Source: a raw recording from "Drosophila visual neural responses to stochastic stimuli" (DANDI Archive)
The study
The authors image neurons of the motion-detection circuit in the optic lobe of living Drosophila by two-photon microscopy while flies view visual stimuli. They alter ion channel expression in single cell types to ask how the timing of excitatory and inhibitory inputs relates to the speed tuning of the direction-selective T4 (light edges) and T5 (dark edges) cells.

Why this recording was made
It is one of many. Going by its label (T4T5_GC6f_Mi1, female), it is a genetic control: Mi1 driver with no manipulation. T4 and T5 express GCaMP6f, brighter when calcium rises (excitation 930 nm). Left: fluorescence, fixed contrast. Right: dF/F against each pixel's 25th percentile in this clip, from -37.5% (black) to +233.7% (white), dim pixels damped. The clip covers 0 to 59.69 s in 195 frames, about 0.31 s apart, each averaging 4 raw frames (raw frames 1-780 of 11199; 13 Hz assumed, though the series header says 3 Hz), so faster changes are blurred. 1 px smoothing, enlarged 2x. Frames appear already motion-corrected (possible black margins and jumps); no bleaching correction. Stimulus identity and times are not stored; horizontal stripes or uniform flicker are probably stray stimulus light. Scale not recorded; view may be rotated or mirrored. The clip was not chosen for its content and may be uneventful.

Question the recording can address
Does T4/T5 calcium fluorescence change during this clip and, if so, where and when?

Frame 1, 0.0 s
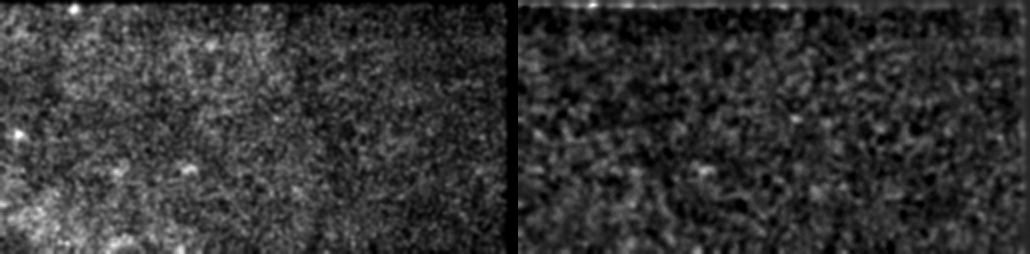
T4 and T5 neurons are the fly's first direction-selective motion detectors. From other work, T4 dendrites in the medulla combine fast excitation from Mi1 and Tm3 with spatially offset inputs, including inhibition from Mi4, CT1 and C3, so that light edges moving one way drive the cell best. T5 does the equivalent for dark edges in the lobula, using Tm1, Tm2, Tm4, Tm9 and CT1. Both send axons to the lobula plate, where four layers each carry one preferred direction. Depolarisation opens voltage-gated calcium channels, and GCaMP6f reports the resulting calcium rise, lagging and smoothing it. By its label this fly carries the Mi1 driver without an altered channel, so T4's input timing should be normal, a reference for manipulated flies.

At the start, the labelled neurites appear near resting calcium. Fluorescence is faint and grainy, somewhat stronger across one half of the neuropil, with a few compact bright puncta that could be axonal boutons, neurite cross-sections or high-expressing processes. I cannot assign them to a layer or to T4 rather than T5. Relative to baseline, the tissue shows scattered, noise-like variation, including within the close-up; one punctum is modestly raised, but a single frame cannot establish a response. The bright strip along the border is probably a motion-correction artefact.

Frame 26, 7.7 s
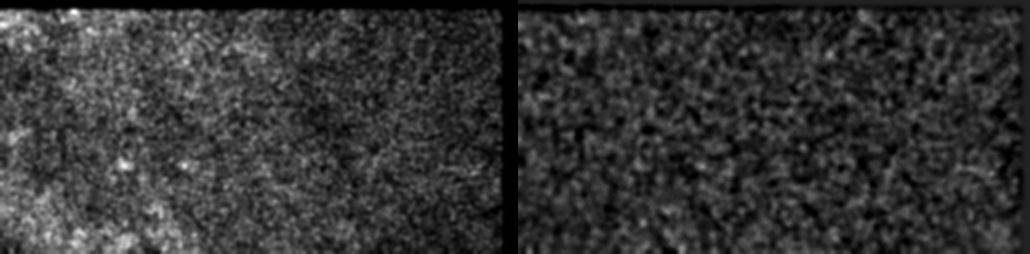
The T4 and T5 neurites stay near resting calcium over these 7.7 s. Relative to baseline, GCaMP6f shows only grain that rearranges from frame to frame, in the close-up as elsewhere, with no patch of neuropil rising and decaying together as a response should.

The paired puncta in the brighter half do change lastingly. The one that looked raised at the start stays bright for about 5 s, then fades and does not recover, while its neighbour slowly brightens. The blank margin widens over the same seconds, so the brain was probably settling slowly into a slightly different imaging plane. That is the likeliest reason the first punctum looked active: it was in focus early on. This drift lit no patch of neuropil.

Quiet is plausible for these cells. In other work, T4 and T5 have low resting activity and respond weakly to static scenes, because a high effective threshold passes mainly coincident, preferred-direction input. The background light across the field is also flat, so nothing suggests a change on the screen. With stimulus times missing, I cannot tell an absent stimulus from an ineffective one.

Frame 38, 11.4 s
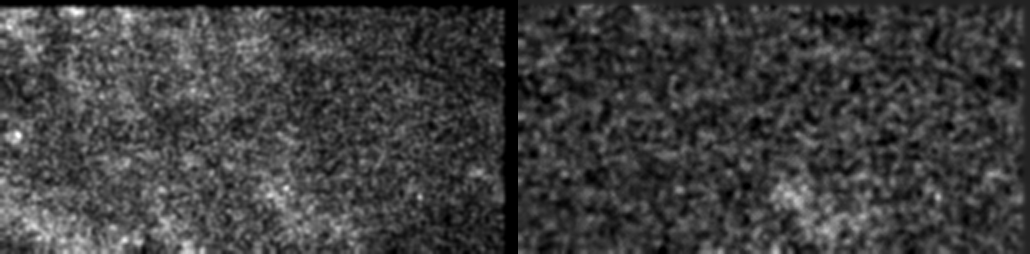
A group of T4 and/or T5 neurites has probably just raised its calcium, the first candidate response in this clip. GCaMP6f is at noise level through 10.8 s. A faint spot appears at the border of the imaged field at 11.1 s, and by 11.4 s a coherent patch brightens in the dimmer neuropil beside the brighter half, with a weaker band continuing toward that border. The rise also shows in raw fluorescence, so it is not just a product of baseline division.

Since about 9 s the background has also climbed by nearly the same amount in bright and dim tissue, as stray light from a brightening screen would and local calcium would not. A light edge filling the screen is the likeliest cause, though the stimulus is not recorded. Neighbouring columns see adjacent points in space, so this patch could be where the edge has reached the cells' receptive fields; light edges would favour T4. Other control flies in this dataset brighten and respond locally within the same few seconds, which one brain's movement would not explain.

Movement is still possible here, because one of the puncta has dimmed and the blank margin has shifted slightly.

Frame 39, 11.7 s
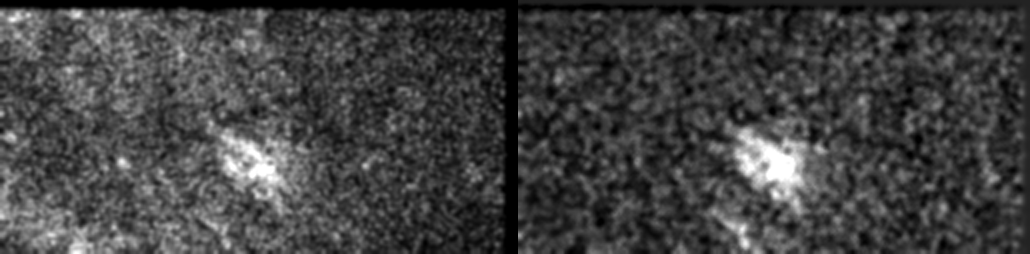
The T4 and/or T5 response is now much stronger, and it has moved. In about 0.3 s a compact group of neurites toward the brighter half, next to the first patch, climbs close to the top of the dF/F scale and stands out in raw fluorescence too. Meanwhile, the weaker band near the tissue edge falls back toward baseline, leaving only a faint tail where the first patch was. A separate short streak of neurites also lights up nearer the edge.

Because the columns are retinotopic, an edge sweeping across the eye would probably recruit neighbours in turn like this, each depolarising as the last relaxes. The streak may belong to another layer or compartment of T4/T5. The brighter half keeps roughly the same layout, so sideways tissue shift explains this poorly and calcium now looks likelier; a brief focus change is not excluded. The speed of the sweep depends on the assumed 13 Hz.

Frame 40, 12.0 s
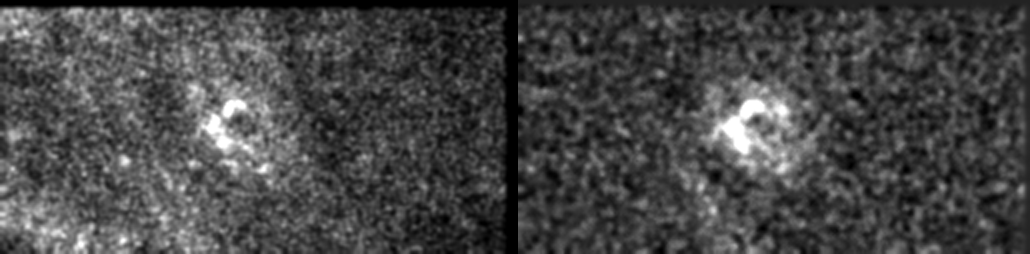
The T4 and/or T5 response has advanced again, still away from where it began. Two compact lobes of neurites beyond the previous peak are now saturated in dF/F and bright in raw fluorescence, each perhaps one or a few axon terminals. The previous core has dropped to a mottled, moderate rise, so its cells are probably past their peak, with calcium being pumped out while the next columns are driven. The streak nearer the tissue edge weakens too, its faint remnant lying further along in roughly the same direction, as a second compartment viewing the same stimulus might.

An isolated punctum in the brighter half stays in place throughout, which argues against tissue shift and further favours a travelling calcium signal. A moving edge is still a guess. Losing this much signal in 0.3 s is quick but feasible for GCaMP6f; if the 3 Hz header were right, the interval would be about 1.3 s and the decay unremarkable.

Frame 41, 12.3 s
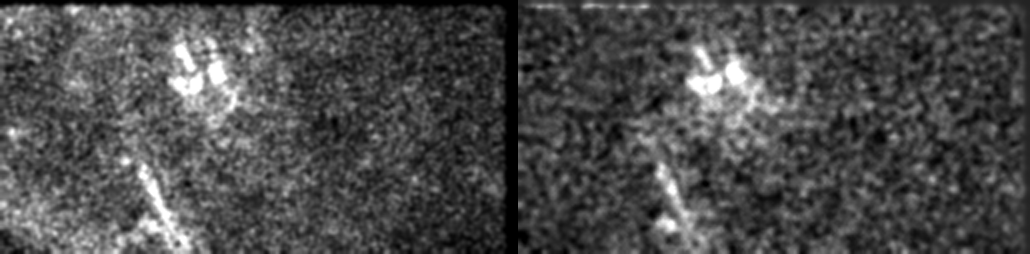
The travelling calcium signal has passed to a new set of T4 and/or T5 neurites, again further from where it began. Three compact lobes and a short rod now saturate GCaMP6f, while the two lobes that peaked at 12.0 s have dropped to a mottled halo. The arrangement is new rather than a shifted copy, and the isolated punctum has stayed put, so sequential recruitment of neighbours explains this better than tissue movement.

A second compartment has joined strongly: near the tissue edge, a long, thin, straight process lights up with a small bouton-like spot beside it, displaced in roughly the same direction from the faint remnant there. It is probably an axon or a bundle of neurites in the plane. Parallel advance in two places would fit two retinotopic maps seeing one moving edge, though that remains a guess.

Each set of neurites falls almost as fast as its successor rises: the group that peaked at 11.7 s keeps about half its raw rise at 12.0 s and a tenth now. GCaMP6f can follow this, since its off-rate in fly photoreceptors is about 200 ms (PMC5472182). Each group's calcium is therefore a brief pulse, as expected when an edge crosses a small receptive field.

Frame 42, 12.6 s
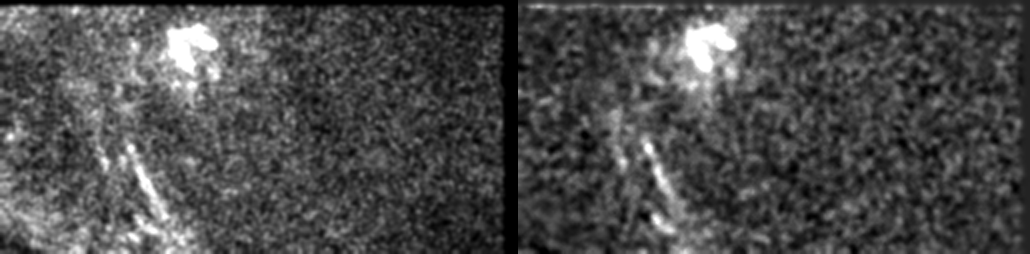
The T4 and/or T5 calcium signal has moved on again and is at its largest so far, as a broad hook of neurites saturates GCaMP6f near the border of the imaged field. The hook's lower arm lies where the short rod was at 12.3 s, so those neurites probably stayed active and strengthened while neighbours beyond joined. Behind them, the previous lobes have dimmed roughly in place, one leaving a moderate spot, which again fits cells relaxing in turn rather than tissue sliding. The isolated punctum has not moved.

In the second compartment, the straight process remains active, but its lit stretch now reaches further inward and its outer end has faded. A thinner, fainter neurite beside it has begun to rise, so recruitment there is partly sideways. Calcium could be spreading along one process, or overlapping parallel neurites could be responding in turn; these frames cannot separate the two.

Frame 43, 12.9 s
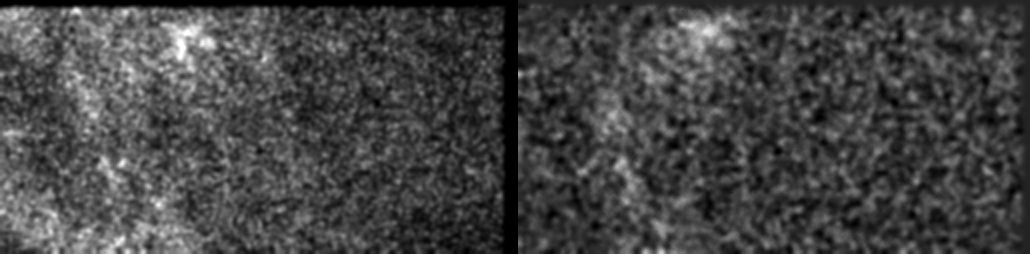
The T4 and/or T5 activity is dying away in both compartments as the travelling signal runs out of the imaged field. The hook keeps a little under half of its raw GCaMP6f rise, and its part nearest the border of the field falls least, as if the last columns being driven lie at or beyond that border. In the second compartment the straight process has lost about four fifths of its rise, but the thinner neurite further along is at least as bright in its inner part as at 12.6 s. Recruitment there has therefore taken one more step sideways before stopping, which argues for parallel neurites answering in turn rather than calcium spreading along one process.

These losses are fast but within reach of GCaMP6f, with an off-rate near 200 ms in fly photoreceptors (PMC5472182), if calcium entry stopped abruptly. If a moving edge was the cause, it has probably left most of these receptive fields. The isolated punctum's steadiness argues against sideways slip but less against movement in depth, and the neuropil looks more diffuse, so a small focus change may still contribute. A repeat along the same path would help separate these.

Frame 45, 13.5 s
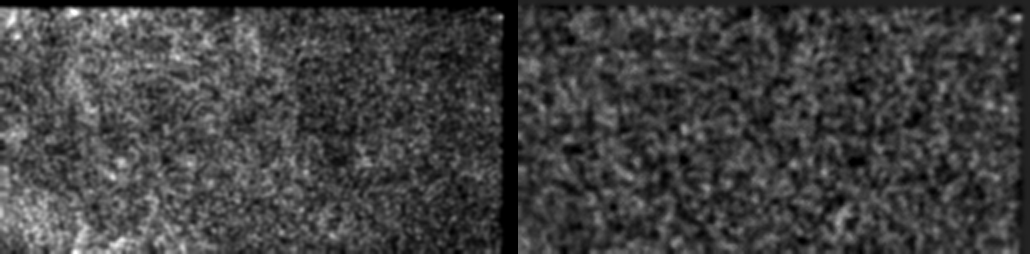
The T4 and T5 neurites have returned to near-resting calcium, ending an episode of roughly 2 s on the assumed clock. By 13.2 s the hook has lost more than nine tenths of its GCaMP6f rise, while the thinner neurite in the second compartment keeps about half of its own. By 13.5 s neither compartment stands out from noise. No successor group lights up, so any moving edge has probably left the imaged columns. Pumps and exchangers would then be clearing the calcium, while the resting threshold keeps the cells quiet.

The background light does not fall with them. It stays near its raised level across the whole field, so the screen is probably bright now. The response therefore tracked the passage of something across the retinotopic map, not the light level itself. That is what motion detectors should do: in other work T4 and T5 hardly respond to full-field flashes (PMC13211874).

The punctum at the outer border of the brighter half flashes at 13.2 s, probably through slight depth movement, but puncta flicker like this in quiet stretches too, so it says little about the episode.

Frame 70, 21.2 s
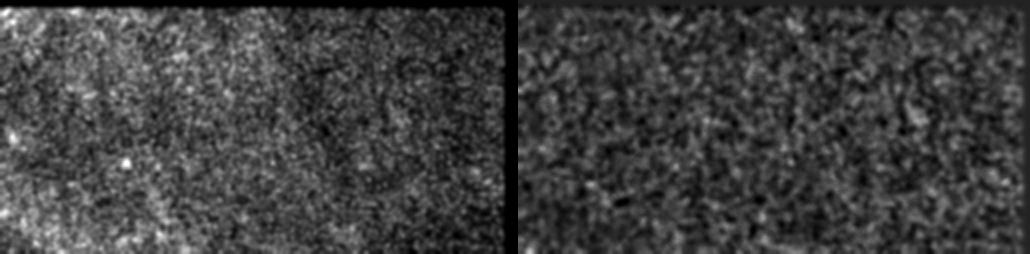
The T4 and T5 neurites stay near resting calcium for these roughly 8 s, with no second travelling response. GCaMP6f shows only grain relative to baseline, including where the hook and the straight process had lit up. A thin, faint neurite at 16.0 s and a small weak patch now, in the dimmer neuropil, are no larger than the flicker.

The background light stays at its raised level throughout, so the screen probably remained bright. Silence under steady brightness fits cells that need coincident, properly timed inputs from neighbouring points: a constant light level changes nothing for Mi1, Tm3 and the inhibitory inputs to compare, so the membrane stays below threshold.

The isolated punctum varies from frame to frame without a clear dF/F rise, probably a stably bright process moving slightly in and out of focus, plus noise. Such movement has not reproduced the ordered wave, which strengthens the calcium reading of 11.4 to 12.9 s.

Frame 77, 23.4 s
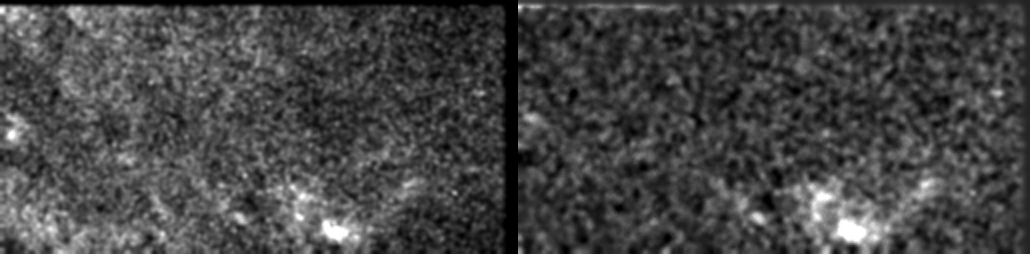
A second group of T4 and/or T5 neurites has probably raised its calcium, about 12 s after the first onset on the assumed clock. GCaMP6f stays at noise level through 22.8 s. At 23.1 s a small spot brightens at the border of the imaged field, in the dimmer neuropil, and by 23.4 s it has become a saturated lobe in the same place. Smaller lobes have joined toward the brighter half, with a fainter oblique band of neurites on the other side toward the tissue edge. Raw fluorescence rises with them.

The background light had just begun to fall from its raised level, at about 22.5 s. If that is the screen darkening, a dark edge is the likelier drive this time, and T5 the likelier responder, although the indicator is in both cell types. Growth from one spot into neighbours suggests newly depolarised columns, though two frames do not give a clear direction.

The isolated punctum is dim from 22.5 to 23.4 s, so a slight depth change may accompany the onset. It was as dim before 23.1 s with nothing lit, so calcium remains the likelier cause, and a recurrence favours stimulus drive.

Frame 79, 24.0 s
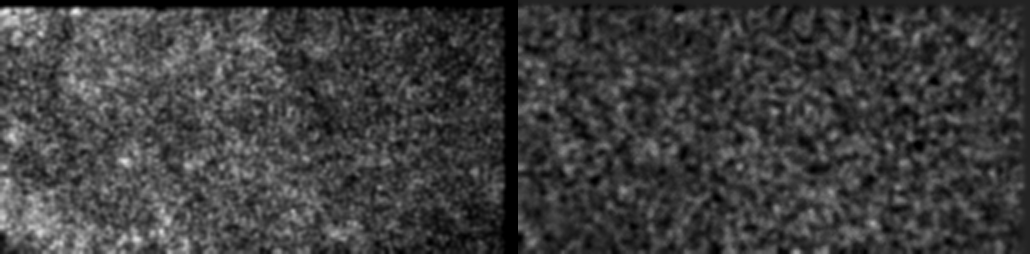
The second group of T4 and/or T5 neurites has returned to near-resting calcium, about 0.9 s after its first spot appeared on the assumed clock. At 23.7 s GCaMP6f keeps a little under half of its raw rise around the former lobes and a trace of the oblique band. By 24.0 s dF/F is at noise level, with a small raw remnant where the brightest lobe was. Fading in place at this rate fits calcium clearance after the drive stops. Unlike the first episode, no strong successors light up: the weak signal at 23.7 s only leans slightly inward from the border, so this was a local response with no firm direction.

The background light keeps falling, so the screen is probably still darkening while these cells have already gone quiet. A dark edge that has passed their receptive fields would do this; a response to overall dimming would be expected to last longer and spread more widely.

Depth movement does not explain the ending well. The isolated punctum becomes clearer as the lobes fade, the reverse of everything slipping out of focus together.

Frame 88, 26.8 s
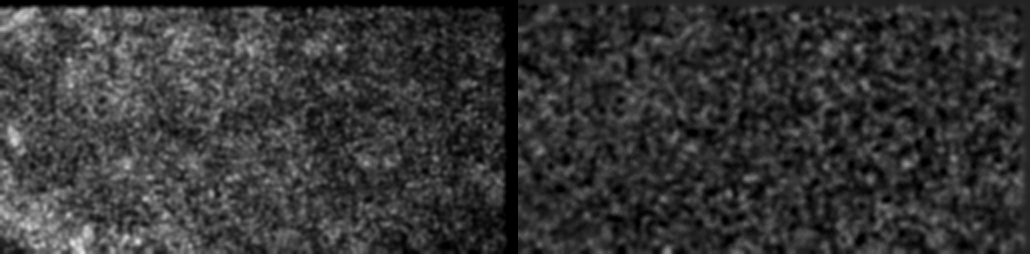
The T4 and T5 neurites stay near resting calcium through these 2.8 s, with no third response and no late recruitment after the second episode. GCaMP6f shows only grain relative to baseline. One tiny spot at 26.5 s is absent by 26.8 s and too small and brief to count as an active neurite. The last raw remnant at the border of the imaged field is still faintly visible at 24.6 s, then merges into the background, consistent with the final clearance of calcium or with loss of focus.

The background light falls steadily through this stretch, almost to the level of the clip's start. If a dark edge is still crossing the rest of the screen, it has left the part these columns view, and the remaining dimming alone does not excite them. That is expected of local motion detectors held below threshold outside their own receptive fields.

A thin process at the outer border of the brighter half shows at 24.6 s and is lost by 24.9 s, and the isolated punctum varies, so the brain moves slightly. This lights no lobes, which supports the calcium reading of both episodes.

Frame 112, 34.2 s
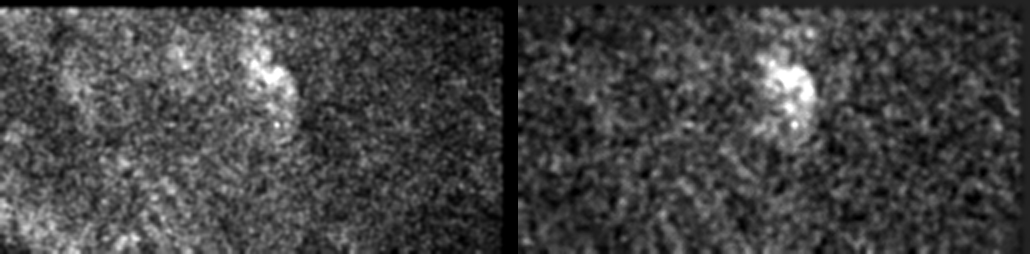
A third group of T4 and/or T5 neurites has raised its calcium, and it has moved in from the border where the first sweep left. GCaMP6f shows only noise through 33.2 s. At 33.5 s a faint patch appears at that border, at 33.8 s it brightens and lengthens inward, and by 34.2 s a curved cluster of lobes further in saturates dF/F where the brighter neuropil meets the dimmer, with raw fluorescence rising too. Its edge is sharp on the dimmer side, perhaps where a layer of terminals ends.

The activity therefore runs opposite to the first sweep, along a strip beside the earlier route. In other work each lobula plate layer carries one direction and neighbouring layers 1 and 2, or 3 and 4, carry opposite ones (PMC5582866). An edge moving the other way across the eye would then excite a neighbouring set of terminals, which is probably what happens here, although layers are not marked.

The background light has started to rise again since about 33 s, as before the first sweep, so a light edge and T4 are again the likelier pair. The isolated punctum is unchanged beyond its usual flicker, so focus change explains little of this.

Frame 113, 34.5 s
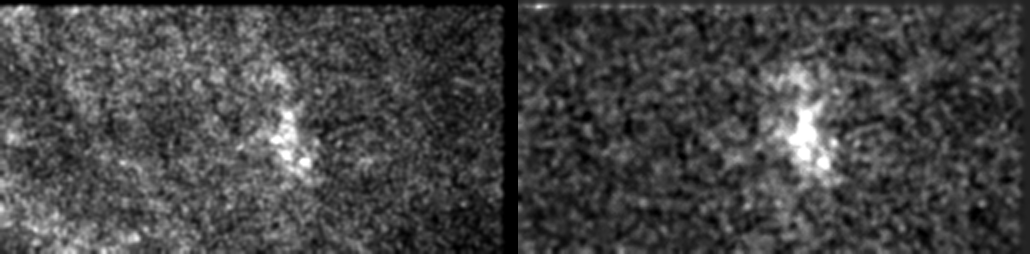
The third T4 and/or T5 response is still travelling, as the first did but in the opposite direction. Within 0.3 s a new chain of neurites saturates GCaMP6f just beyond the curved cluster, along the junction between brighter and dimmer neuropil. It has a thick, branching core and two or three bouton-sized spots at its leading end, also bright in raw fluorescence. The former cluster has fallen to a mottled remnant in place. The small spot ahead of that cluster at 34.2 s lies close to the new core, so it may have been an early recruit.

A remnant left behind and a newly arranged chain ahead argue against sideways tissue slip. Neighbouring columns crossing threshold in turn, probably as an edge moves over their receptive fields, fit better. The signal advances by about the same distance per frame as in the first sweep, as it would if the two edges moved at one speed and the map is even. The cluster keeps about half its raw rise after 0.3 s, as groups did in the first sweep, which GCaMP6f can follow. The background light is still climbing.

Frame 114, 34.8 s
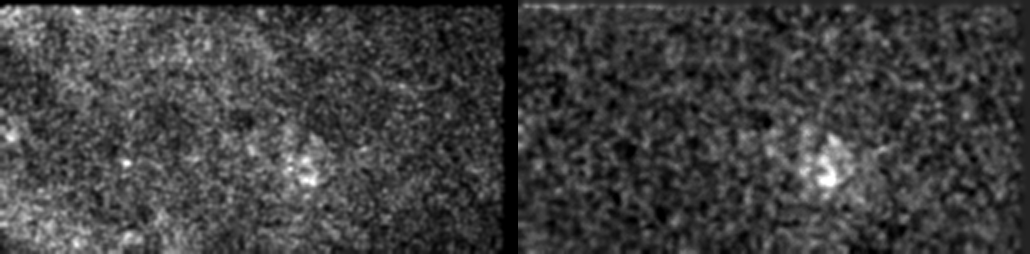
The third T4 and/or T5 response is still advancing the same way, but it now involves fewer neurites. A small hook of GCaMP6f signal has lit up just beyond the former leading end, bright in dF/F and weaker in raw fluorescence than the previous chain. The thick core behind it has dropped to a remnant of roughly a quarter of its raw rise. Two bouton-sized spots at the front of the earlier chain appear to persist in place, somewhat dimmer, as the hook extends past one of them. Terminals holding their position while activity passes along them is what successive recruitment predicts, and sideways slip does not.

A smaller active group could mean that the drive is weakening or that fewer responding neurites lie in this plane. The isolated punctum looks sharper than a frame ago, but by no more than its usual flicker, and the core's loss is within what GCaMP6f can report once calcium entry stops. Focus is therefore not needed to explain it. A moving edge remains the likelier, unproven cause.

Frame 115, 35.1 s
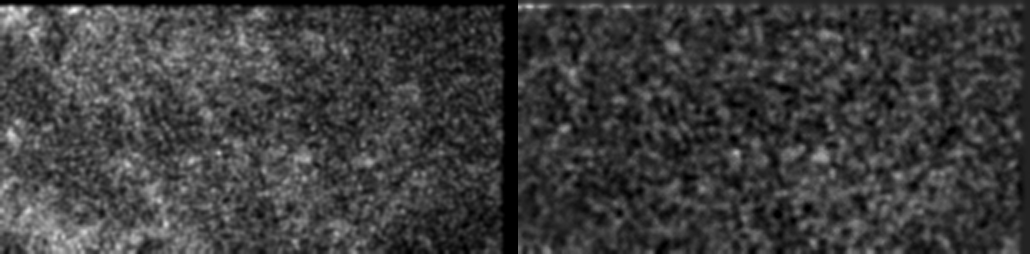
The third T4 and/or T5 response has ended, with the neurites back near resting calcium and no successors lit beyond the hook. GCaMP6f keeps only a weak blob near the hook's rear end, the end nearer the earlier core, and a trace along its bend. The strongest part, at the leading end, has dropped to noise, and raw fluorescence shows only a faint spot. A residue left in place suggests calcium clearance after the drive stopped, perhaps because an edge left these receptive fields or the imaged plane.

The whole sweep lasted about 1.5 s from its first trace at the border, close to the first one, and only about a tenth of its route overlaps tissue lit then. Two opposite sweeps using largely separate neurites is what direction selectivity predicts, with each edge exciting only the cells that prefer its direction.

The isolated punctum dims now, but it did not dim as the two earlier episodes ended and was no different at 34.2 s than in quiet frames. Focus therefore does not track the signal, and sequential calcium recruitment remains the likelier reading.

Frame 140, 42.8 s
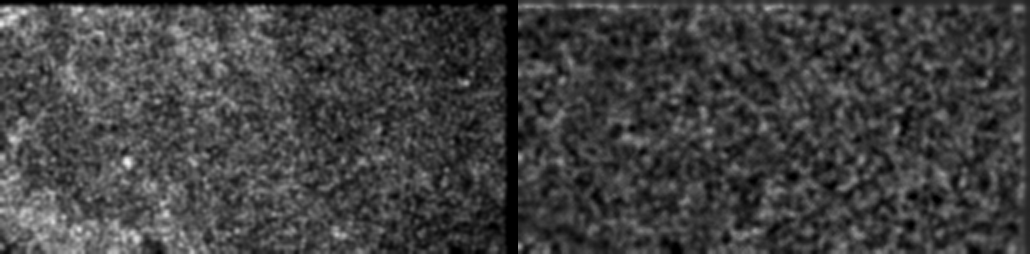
The T4 and T5 neurites stay near resting calcium through these 7.7 s, with no fourth response. The weak residue of the third episode is gone by 36.3 s. After that, GCaMP6f shows only shifting grain relative to baseline, including along the route the third response took.

The background light finishes climbing by about 38 s and then stays level, so the screen is probably bright and still, as it seemed to be after the first sweep. The cells are again silent under it. Two bright plateaus without activity make it likely that these neurites answer moving edges rather than brightness as such.

The isolated punctum flickers throughout with no clear dF/F rise. Depth movement of this size evidently does not create lobes by itself, a little more support for calcium in the earlier episodes.

If the light follows the earlier pattern, it should fall next, and a response near 44 to 46 s would fit the 10 to 12 s spacing so far.

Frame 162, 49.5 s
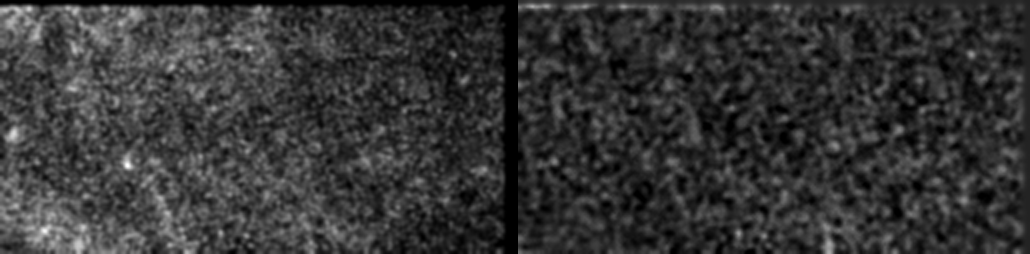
A fourth, weak T4 and/or T5 response travels through the neuropil from 46.2 to 46.8 s. At 46.2 s a mottled patch rises modestly where the brighter half meets the dimmer. At 46.5 s it reaches further along that junction, and by 46.8 s the raised tissue has moved on again while the first part has returned to baseline. It is gone by 47.1 s. The signal is far smaller than in the third response, but it follows almost the same route in the same direction.

The background light falls from about 45 s to near its low level by 49.5 s, so the screen was probably darkening. If so, a dark edge moved in the direction of the previous light edge. T4 and T5 cells with the same preferred direction end in the same lobula plate layer (PMC5582866), so one strip of tissue could carry T4 activity for the light edge and weaker T5 activity for the dark one. That assignment is a guess, because both cell types carry the indicator.

A thin oblique neurite and the isolated punctum come and go without a clear dF/F rise, probably through depth movement. A small streak at the border of the imaged field is too isolated to call a response.

